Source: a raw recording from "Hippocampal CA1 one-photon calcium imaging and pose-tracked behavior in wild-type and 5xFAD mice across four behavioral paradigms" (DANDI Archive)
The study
The authors imaged dorsal hippocampal CA1 through a GRIN lens with a head-mounted miniscope while a camera tracked behaviour in open fields and a contextual fear task. Some groups compare genotypes and saline with MK-801.

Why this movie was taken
It is one of 201 sessions from 47 mice, collected to study how CA1 cells represent place, movement, objects and context; it was not chosen for its content. Mouse F01, 5xFAD male, 12 months, explores a round 98 cm arena on day 1 of 3; it is in the MK-801 group but had no injection that day. GCaMP6s brightens as calcium rises. Left: fluorescence, fixed contrast. Right: local dF/F above each pixel's 30th percentile, diffuse background removed, black 0 to white +103.8%; field-wide changes show only on the left. The clip starts 657 s into the session and lasts 59.43 s: 178 frames, each averaging 10 (about 0.34 s), from motion-corrected, lossy video. Pixels 2.12 µm. Speed is mostly 11-16 cm/s in 0-8 s, 2-3 in 8-16 s, 10-11 in 16-20 s, about 1 in 20-36 s, then variable, 1-10. Rearing is scored at 45.0-46.1 s; the mouse is by the wall except at 1.2-4.6 s (middle zone).

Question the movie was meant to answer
Which CA1 cells change in calcium, when and where, and does this relate to the mouse's movement, rearing or position?

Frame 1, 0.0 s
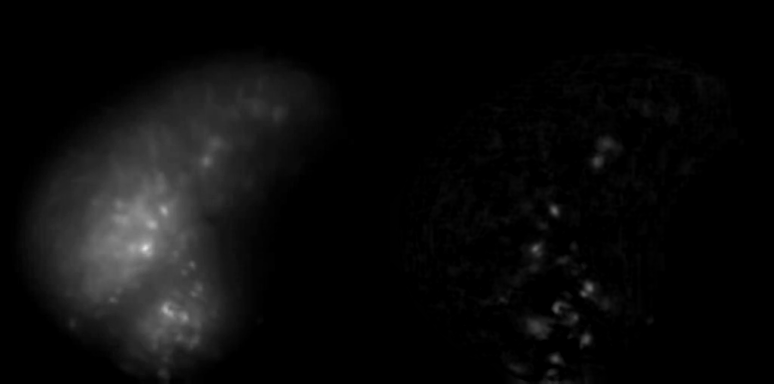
Dorsal CA1 is seen here through a GRIN lens, and the compact spots are probably pyramidal cell bodies, blurred by one-photon imaging. When such a neuron fires, especially in bursts, calcium enters through voltage-gated channels and GCaMP6s brightens; the indicator decays over a second or more, so the signal outlasts the spikes. In other work, CA1 pyramidal cells fire sparsely, many of them at particular places, and running and resting engage different network states. This 12-month 5xFAD mouse carries an amyloid-driving genotype that, in other studies, disturbs hippocampal excitability and place coding. The recording asks which cells become active as it runs, pauses and rears; no drug was given that day.

The mouse is running along the wall, and a small subset of cells is moderately above its own baseline. Most of these lie in the lower cluster, with two near the brightest tissue and an adjoining pair farther up. Elsewhere the dF/F is near zero even where raw fluorescence is high, so that glow mainly reflects resting indicator and out-of-focus tissue. The broad, soft patch is probably deeper cells or neuropil; the arc is too large for one soma, so neighbouring cells or residual tissue movement could explain it. One frame cannot show whether these signals are rising or decaying.

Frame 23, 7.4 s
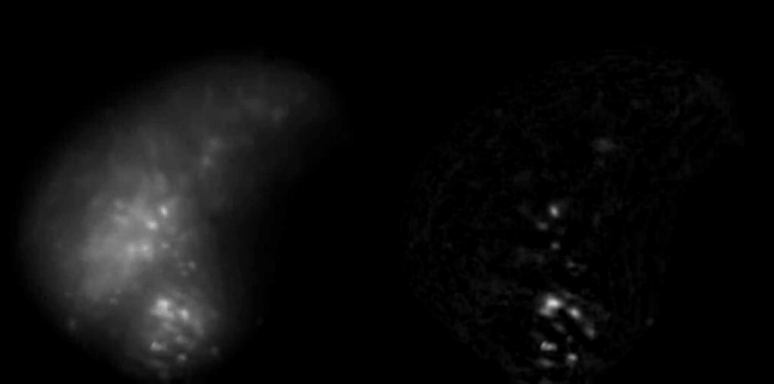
As the mouse keeps running, activity passes between different CA1 cells while the tissue as a whole glows only a little brighter. Near the brightest tissue, one cell rises at 1.0 s, together with weaker neighbours, and stays elevated, suggesting repeated firing, since a single brief GCaMP6s transient should have largely decayed by 7.4 s. The cell between it and the lower cluster fades. In the adjoining pair farther up, one cell fades while the other first rises, peaking near 2 s, before both wane.

Within the lower cluster, a group on its outer side brightens at 1.3-2.4 s and then declines; a cell near the base rises by 3.7 s and persists; cells at the top, modest earlier, are strongest by 7.4 s. The soft patch fades over about 4 s, fitting slow calcium decay in deeper cells or neuropil.

This turnover spans the mouse's excursion into the middle zone (1.2-4.6 s) and return to the wall, so place-related firing is plausible, but one pass cannot separate place from time or heading. The diffuse glow rises by roughly a tenth at about 1 s and stays up, so neuropil and out-of-focus cells may share a common drive during running.

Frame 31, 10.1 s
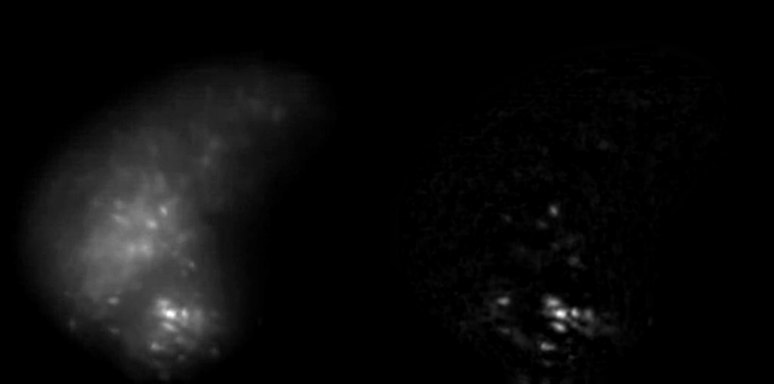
As the mouse slows from running to about 2-3 cm/s near 8 s, CA1 shows two responses: the diffuse glow falls across the tissue, while individual activity passes to a new set of cells. The glow peaks at 7.7-8.1 s and drops by about 15% over the next 2 s in cell-poor tissue, as if neuropil and out-of-focus cells lose a run-related drive, though head movement could also affect it. In the lower cluster, the neighbour of the top cells brightens by 7.7 s, holds until about 9.1 s, then weakens. The base cell gains a soft halo over the same period, probably from out-of-focus cells or neuropil, and loses it by 10.1 s.

A cell between the top pair then appears at 9.7 s and is among the strongest at 10.1 s, while a separate cell outside the cluster rises within one frame. Such fast onsets fit spike bursts. The isolated cells keep their positions, arguing against a whole-field shift, though local overlap remains possible.

The persistent cell near the brightest tissue dims slowly, as if its firing is tapering off. The latest onsets trail the slowdown by nearly 2 s, so they could reflect place, a pause-related network state or chance.

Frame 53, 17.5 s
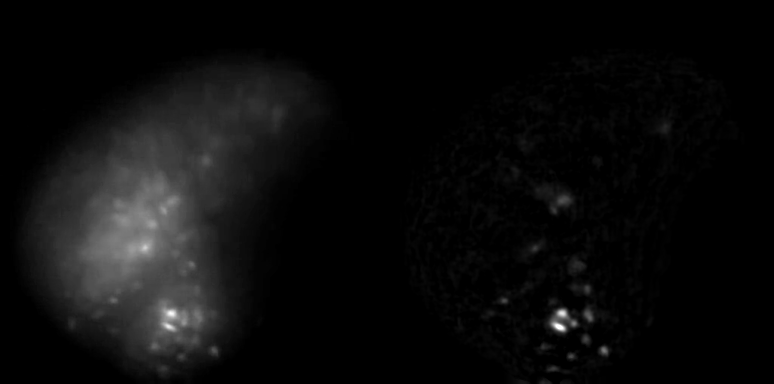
During the slow-moving stretch, CA1 settles onto a small, stable set of active cells; as the mouse runs again from about 16 s, it recruits others and the whole tissue brightens. Raw fluorescence climbs across the field from 16.1 s, reaching about 15-20% above its slow-stretch level by 17.5 s even where no cell is resolved, which fits run-related activity in neuropil and out-of-focus cells. In the lower cluster, one of two strong neighbours brightens further by 11.4 s and both stay high through 17.5 s. Calcium held this long implies repeated spiking, not one decaying transient. The isolated cell outside the cluster and the persistent cell near the brightest tissue instead fade over several seconds, consistent with waning firing.

By 17.5 s, within 1.4 s, several cells brighten along the cluster's outer side, and a soft patch beside the fading upper cell suggests deeper cells or neuropil. A small outer cell that had risen by 12.4 s and nearly faded by 16.1 s brightens again, so it is not tied simply to running.

The recruitment fits a locomotor state or newly entered place fields, but one run onset cannot separate them. Isolated spots keep their positions, though a small focus shift remains possible.

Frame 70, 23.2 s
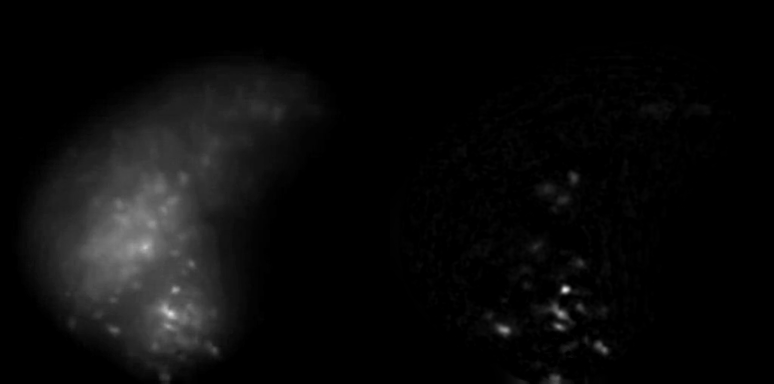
CA1 again swaps active cells as the run ends, and the swap begins before the mouse stops. Between 18.5 and 19.5 s, while it is still running, a cell at the top of the lower cluster brightens sharply. It stays strong through 23.2 s, so it probably keeps firing after speed drops to about 1 cm/s at 20 s, and stopping cannot have triggered it. The diffuse glow behaves differently: it stays raised until about 20 s and then sinks by some 15% over the next few seconds, following the stop.

The two strong neighbours, active through the slow stretch and the run, dim gradually from about 19.5 s, so speed alone does not explain them. The upper one changes shape by 21.2 s, perhaps because an overlapping cell is active. Most outer-side cells recruited with the run also weaken, fitting either a locomotor state or place fields being left.

A soft patch in the far upper arm appears at 19.5 s, holds for under 1 s and fades over 3 s, probably deeper cells or neuropil. By 23.2 s a cell outside the cluster turns on within about 1 s, showing that immobility does not silence CA1.

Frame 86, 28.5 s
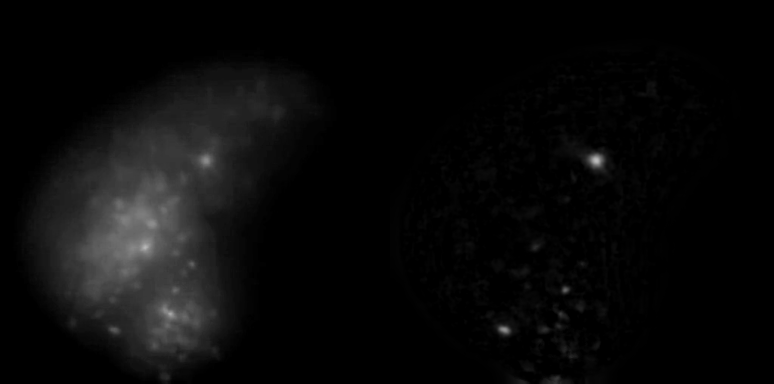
While the mouse stays nearly still, CA1 activity thins to a few cells, and then one neuron that had been quiet for many seconds fires strongly. Most of the lower cluster fades between about 24.8 and 28.5 s, including the cell at its top that came on during the run. This gradual loss fits reduced firing plus slow calcium and indicator decay. The cell outside the cluster stays bright for over 5 s, so it probably keeps firing.

At the base of the upper arm, a cell with no clear signal at 25.9 s is bright by 26.9 s, peaks near 27.5 s and is still high at 28.5 s. Its position matches one member of the adjoining pair that was moderately active as the clip began, during running, so this neuron is not tied to rest alone. The fast rise and slow fall suggest a spike burst or several in succession; its broad halo is probably scattered or out-of-focus light. Because it starts about 6 s after the mouse stopped, neither stopping nor steady position easily explains it. A small head movement, or reactivation during rest as known from other work, is possible, but calcium at this frame rate cannot show ripples.

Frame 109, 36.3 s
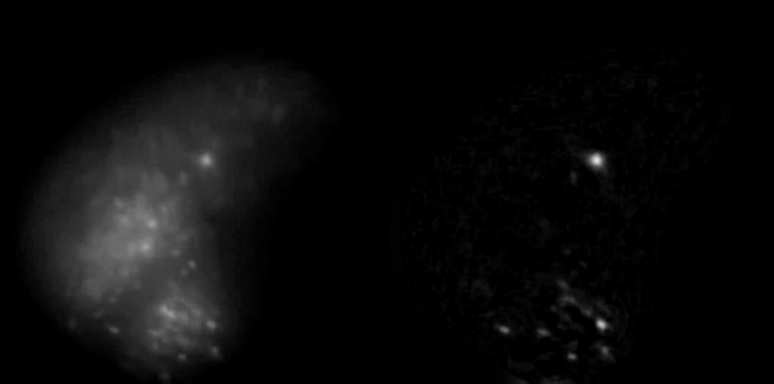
CA1 keeps recruiting cells while the mouse stays at about 1 cm/s, and the neuron at the base of the upper arm fires again. Its calcium declines until about 33.6 s, then jumps by 34.9 s and stays high. This second rise without a run makes reactivation at rest or firing tied to the current position plausible; the latter weakens the earlier note's doubt about place, since a place cell can fire intermittently within its field.

In the lower cluster, a cell facing the isolated outside cell turns on between 29.9 and 31.2 s, then fades over about 5 s. The outside cell dims too, probably as its firing wanes. Weaker signals appear at the cluster's top, base and opposite edge by 32-34 s.

At 36.3 s one cell on that opposite edge brightens sharply, near the end of the still period. The streaky band beside it could be several overlapping cells or a local tissue shift, although isolated cells hold position.

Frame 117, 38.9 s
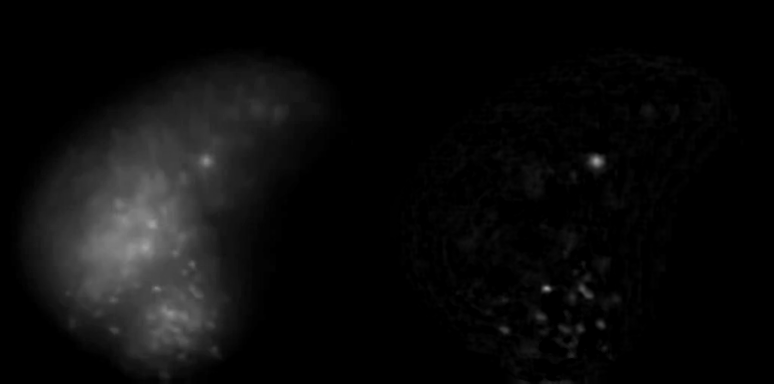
CA1 shifts to a new mix of active cells as the still period gives way to variable movement, and the tissue as a whole begins to glow again. The neuron at the base of the upper arm dims smoothly from 36.6 to 38.9 s but stays the largest bright spot, fitting slow calcium and indicator decay as firing wanes.

The cluster-edge cell that brightened at 36.3 s also fades. The streaky band beside it loses about a third of its signal by 37.3 s and keeps fading afterwards, a rate that slow GCaMP6s decay in several overlapping cells can explain.

Between 38.3 and 38.6 s, a compact cell just above the lower cluster turns on within one frame and stays strong, while several cells along the cluster's upper outer side rise with it. Joint recruitment by movement or position is possible. Cells in and around the cluster hold their positions, so a focus shift can be only small. From about 38.3 s raw fluorescence climbs by roughly a tenth across the field, as at the earlier run onset, which fits rising neuropil and out-of-focus activity as movement resumes.

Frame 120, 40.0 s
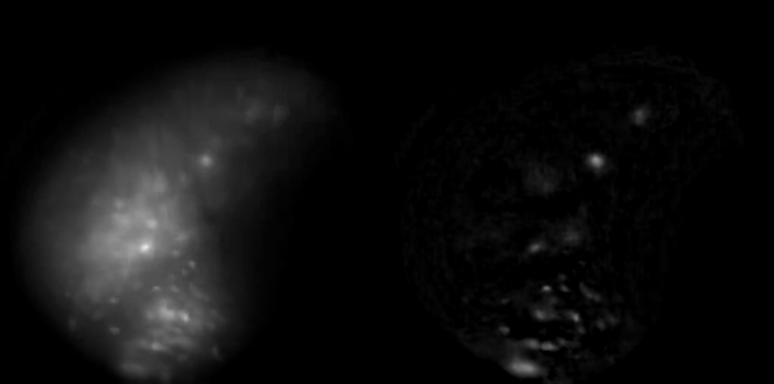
CA1 brightens across the whole field as the mouse begins to move more, and against this rise a few cells and a patch at the tissue rim switch on. Raw glow in cell-poor tissue climbs by about a tenth between 38.9 and 40.0 s, probably from neuropil and out-of-focus cells. One neuron in the brightest tissue brightens at 39.6 s and further by 40.0 s, while the cell just above it barely changes, so a spike burst is likelier than a focus shift. Its dF/F is only moderate, probably because the bright baseline dilutes the rise. A soft spot in the far upper arm also rises from 39.6 s, perhaps a deeper cell, while the neuron at the arm's base stays bright and dims slowly.

Beyond the base of the lower cluster, a broad patch at the tissue rim emerges at 39.6 s and is clear by 40.0 s in both raw fluorescence and dF/F, with soft streaks beside it. It is larger than one soma, so several overlapping cells or their neuropil are probably active together. The outer-side cells weaken in dF/F, but their raw fluorescence falls little; background removal against the rising glow exaggerates their loss. Cells across the cluster keep their positions to within a few micrometres, so bulk tissue movement is unlikely. Two neighbouring cells in the cluster also brighten at 40.0 s.

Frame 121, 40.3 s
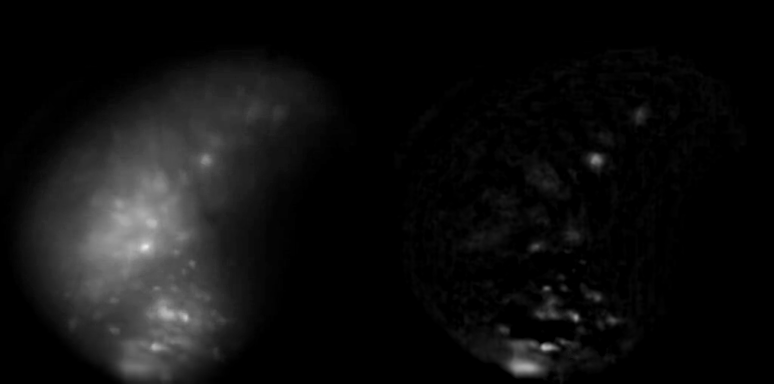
Calcium keeps rising at the rim of CA1 and across the tissue, and nothing here needs the tissue to have moved. The rim patch gains about half again in raw fluorescence within 0.34 s. A compact spot at the cluster's base, already rising at 40.0 s, doubles its dF/F in the same step, which fits a cell firing in a burst at the edge of the active region. The strip between this spot and the two bright neighbours shows zero dF/F, yet its raw fluorescence goes up, so the dark band is mostly a product of background removal beside a bright source and not a loss of calcium. An elongated streak on the outer side resolves into separate spots as one of them brightens, and cells in and around the cluster hold position.

The neuron in the brightest tissue does not rise further; its dF/F slips slightly as the glow around it increases, so the burst at 39.6-40.0 s was probably brief. The diffuse glow itself is now about 40-50% above its resting level, more than during the earlier faster runs, so speed alone does not set it. The neuron at the base of the upper arm stays high, probably still clearing calcium.

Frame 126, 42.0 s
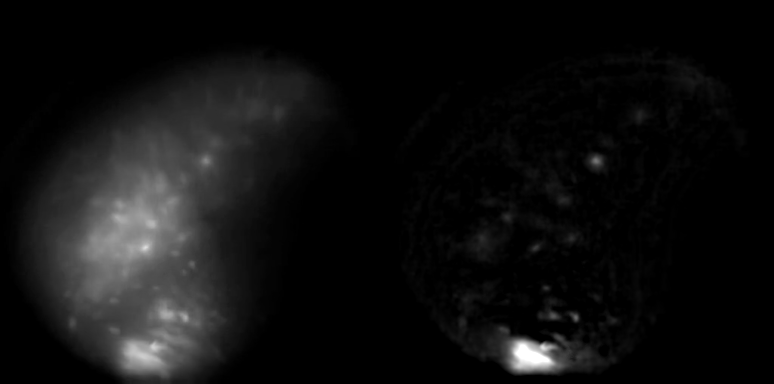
A large patch of CA1 at the tissue rim brightens steadily, a regional calcium rise. It extends inward toward the cluster's base by about 40.6-41.0 s, then intensifies, with its leading edge creeping toward the cluster's outer side, until its centre reaches the top of the dF/F scale; raw fluorescence rises with it. The patch is far larger than one soma, so many overlapping cells or their neuropil are probably involved. The two bright neighbours hold position, and background removal near so bright a source probably deepens the dark strip beside it.

Elsewhere activity eases: the neuron at the base of the upper arm, the far-arm spot and the cluster's outer-side cells dim gradually. The diffuse glow stays well above its resting level but dips by about 5% from 40.6 s while the rim climbs, so the glow is not simply light scattered from the rim.

A local event such as abnormal synchrony is possible. In other work, viral expression of calcium indicators can itself produce slow, spatially confined calcium waves in CA1 (PMC11265795), so the 5xFAD genotype is not the only candidate cause. The growth precedes scored rearing by 3 s or more, so rearing itself did not start it.

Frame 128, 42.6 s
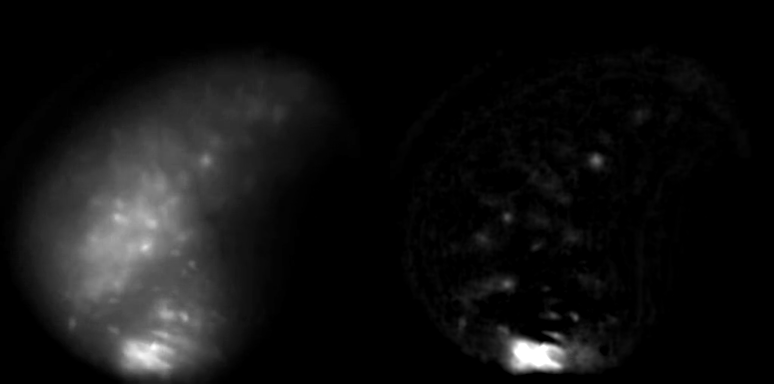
The regional rise at the CA1 rim is still growing, and the rest of the tissue brightens again with it. The rim patch widens toward the cluster's outer side by 42.6 s and its raw fluorescence climbs. Because its centre is already at the top of the dF/F scale, only the raw signal shows that it has not peaked. Continued calcium entry into many overlapping cells or processes, with new ones joining at the outer edge, fits this.

Across the field, raw glow rises by 5-10% between 42.0 and 42.6 s, in the brightest tissue, the upper arm and the dim edges alike, reversing its earlier dip. The mouse is moving at about 8 cm/s, so a movement-related rise in neuropil and out-of-focus cells is plausible. Within the brightest tissue, a soft focus appears at its lower margin at 42.3 s and doubles by 42.6 s, while a compact cell higher up becomes clear from 42.0 s. The darker tissue between this region and the rim brightens too in raw fluorescence, so scattered light from the rim may contribute there; no wave is seen crossing that gap. The neuron at the base of the upper arm dims only slightly. Scored rearing is still over 2 s away.

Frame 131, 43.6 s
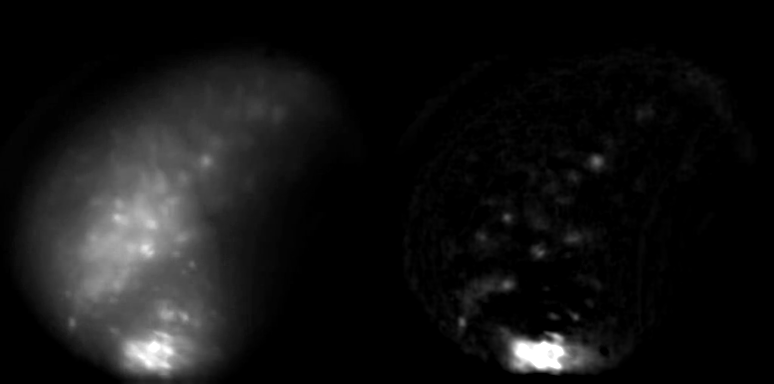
Calcium activity at the CA1 rim keeps moving toward the cluster's outer side, while a neuron at the inner margin of the brightest tissue rises again. At the rim, the raw peak shifts outward and breaks into compact bright spots, while the nearby streak merges with the patch. The side where the event began has stopped rising. Cells or processes are therefore being recruited in order along the rim, and the compact spots suggest somata as well as neuropil.

The inner-margin neuron, the one that brightened at 39.6 s, is only a faint, elongated spot until 43.0 s, then becomes larger and brighter at 43.3 s and holds at 43.6 s, in raw fluorescence as well as dF/F. This modest second rise fits another spike burst. Its mottled outline could mean an overlapping neighbour or a slight focus shift, but the cell above it and the neuron at the base of the upper arm barely change, so a field-wide shift is unlikely. A weaker source farther toward the inner edge also steps up at 43.6 s.

The soft focus with its curved tail simply persists, and the diffuse glow goes on rising. Rearing is not scored until 45.0 s, so a link to preparing to rear is only a guess.

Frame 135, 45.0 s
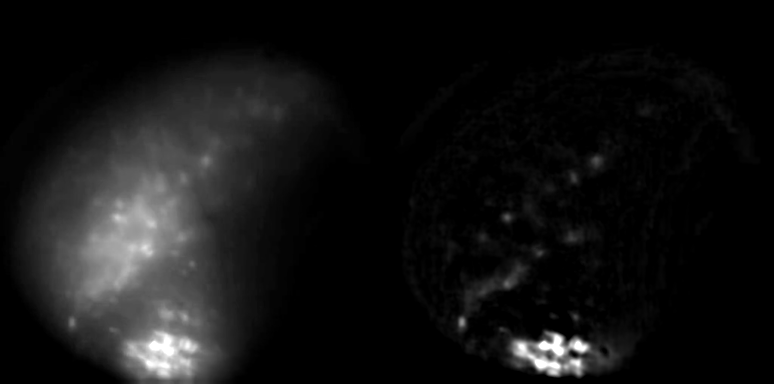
At the CA1 rim, the calcium rise is travelling: it resolves into separate, probably somatic, sources and recruits neighbouring tissue toward the cluster's outer side as the side where it began fades. Since about 40 s the front has crossed some 160 µm, close to 35 µm/s. The patch's soft glow gives way to compact bright spots. On its outer edge a faint haze at 44.3 s becomes a distinct spot by 44.7 s and is intense at 45.0 s, in raw fluorescence too. This fits successive recruitment of tightly packed neurons; background removal probably exaggerates the dark gaps. In other work, slow calcium waves in CA1 after viral indicator expression travel at 5-25 µm/s (PMC11265795), somewhat slower than this front.

Along the lower margin of the brightest tissue, the curved tail extends toward the inner-margin neuron by 44.3 s and then holds. Diffuse neuropil or deeper-cell activity is plausible, but because the band follows the tissue edge, slight sliding could also produce it. The inner-margin neuron dims as if its burst has ended, and the neuron at the arm's base keeps fading.

These changes began before rearing was scored at 45.0 s, so rearing itself did not start them.

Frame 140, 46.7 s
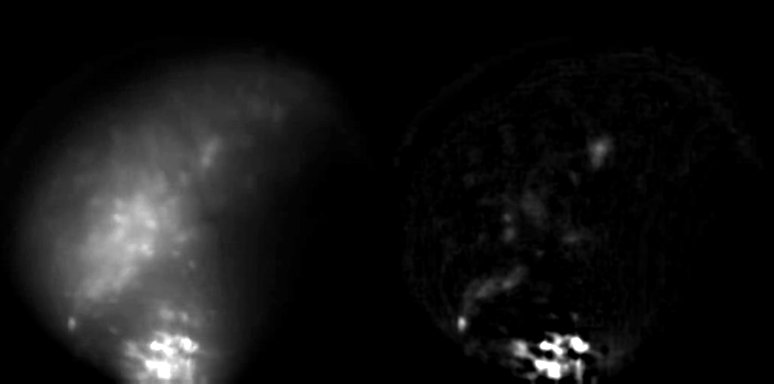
As scored rearing (45.0-46.1 s) ends, CA1 recruits two new sources while the whole tissue brightens. At the base of the upper arm, a larger, softer source rises mostly between 46.0 and 46.3 s in both raw fluorescence and dF/F. It is centred about 25 µm beyond the fading neuron, where the other member of the pair active at the start lies, so that neighbour is probably the one firing. In the brightest tissue a compact cell, dark until 45.7 s, also turns on by 46.3 s. Such fast, separate onsets fit spike bursts. Other small cells nearby persist or dim only slowly, and the isolated cell at the end of the curved band stays sharp, which argues against a focus shift as the mouse comes down.

The diffuse glow climbs by nearly a tenth from 45.7 s across much of the field and peaks near 46.7 s, with a haze in the brightest tissue; a rear-related drive to neuropil is possible, but so is an effect of head movement.

The rim remains intensely active, and its balance goes on shifting outward: the source facing the isolated cell dims, while one on the opposite side enlarges by 45.7 s. One rear cannot link any of these changes to rearing.

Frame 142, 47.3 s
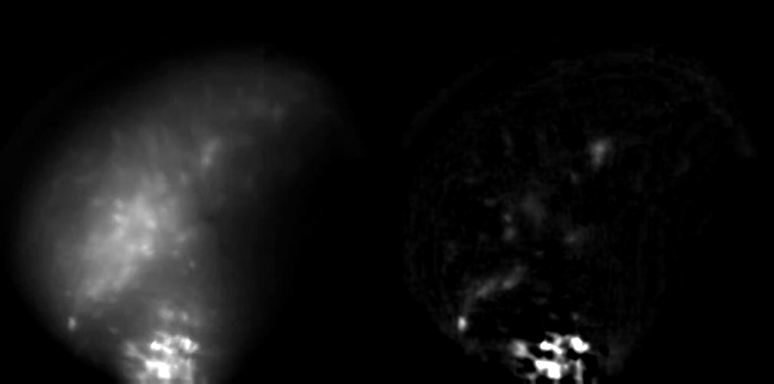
CA1 recruits no clear new cell in the second after rearing ends; activity persists or wanes, and the rim event begins to subside. Diffuse glow dims by several percent across much of the field in raw fluorescence, and the central dF/F haze of the brightest tissue and the curved band weaken a little. The cells within this tissue keep their shapes and positions, so falling calcium in neuropil or deeper cells fits better than another focus shift, although the change is small.

The soft source at the base of the upper arm stays in place and fades only slightly, more than 1 s after it appeared. This fits slow GCaMP6s decay after a burst, but a lasting focus change is not excluded. The isolated cell at the band's end remains bright.

The rim sources keep almost the same pattern, and their saturated centres hide modest change in dF/F. Their raw fluorescence, however, falls by roughly a tenth between 46.7 and 47.3 s, on the side where the event began and on its outer side alike. Calcium has stayed high for several seconds, implying sustained or repeated entry that outlasts the rear, but that entry now seems to be easing.

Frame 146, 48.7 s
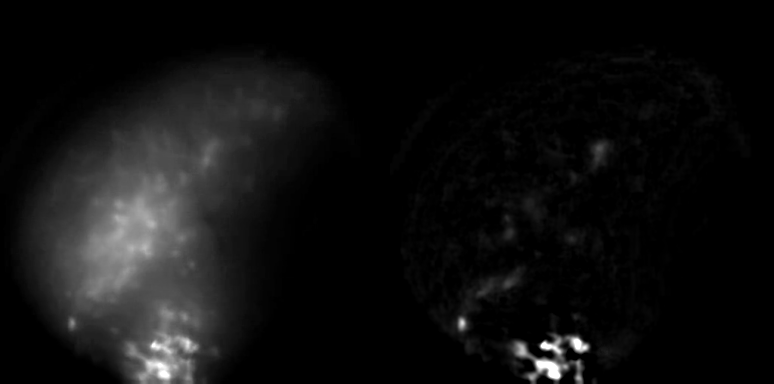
CA1 goes on quieting, with no clear new cell switching on. The source at the base of the upper arm fades and narrows smoothly while staying in place, now more than 2 s after it appeared. This favours slow GCaMP6s decay after a burst, so the lasting focus change left open at 47.3 s is less likely.

Across the brightest tissue, raw glow keeps falling in small steps, and the dF/F haze and curved band thin with it. Cell positions and outlines hold, so waning calcium in neuropil or deeper cells remains the better reading. The isolated cell at the band's end stays bright, probably through continued firing.

The rim sources keep their arrangement and their centres remain saturated in dF/F, but raw fluorescence falls by about 15-20% throughout the region between 47.3 and 48.7 s, not in one part only. Calcium entry there is clearly easing, beyond the several percent lost by the surrounding glow, although the region is still far above its resting level.

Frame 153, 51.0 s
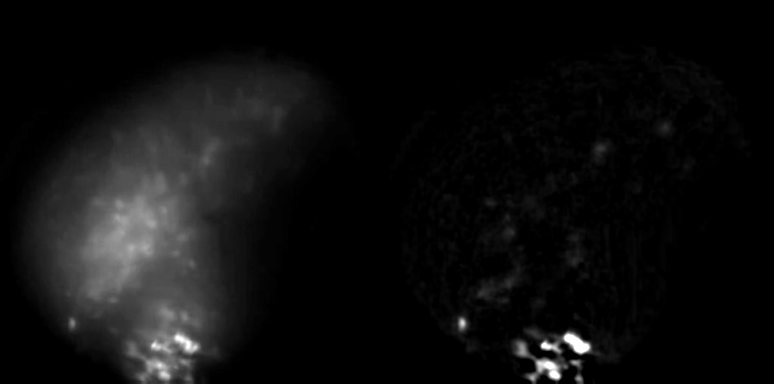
The active CA1 region at the rim is now changing piecemeal, with some sources winding down as others gain. Its lower part loses raw fluorescence steadily, extending the slip seen at 48.7 s, as if calcium entry there is easing. Meanwhile the source farthest from the isolated cell strengthens from 49.4 s. By 50.4-51.0 s it has grown a second lobe toward the brightest tissue, clear in raw fluorescence as well. A tightly packed neighbour starting to fire fits this, and such independent timing argues against one synchronous discharge of the whole patch. Paired gain and loss could also come from tilt, and a faint streak that appears nearby at 49.7 s keeps that open, although the isolated cell holds position.

In the far upper arm, a small, weak spot appears at 50.7 s and persists at 51.0 s, probably a modest transient in one cell. The source at the arm's base and the curved band keep fading. With the rear over about 4 s earlier, it is an unlikely immediate trigger for these onsets.

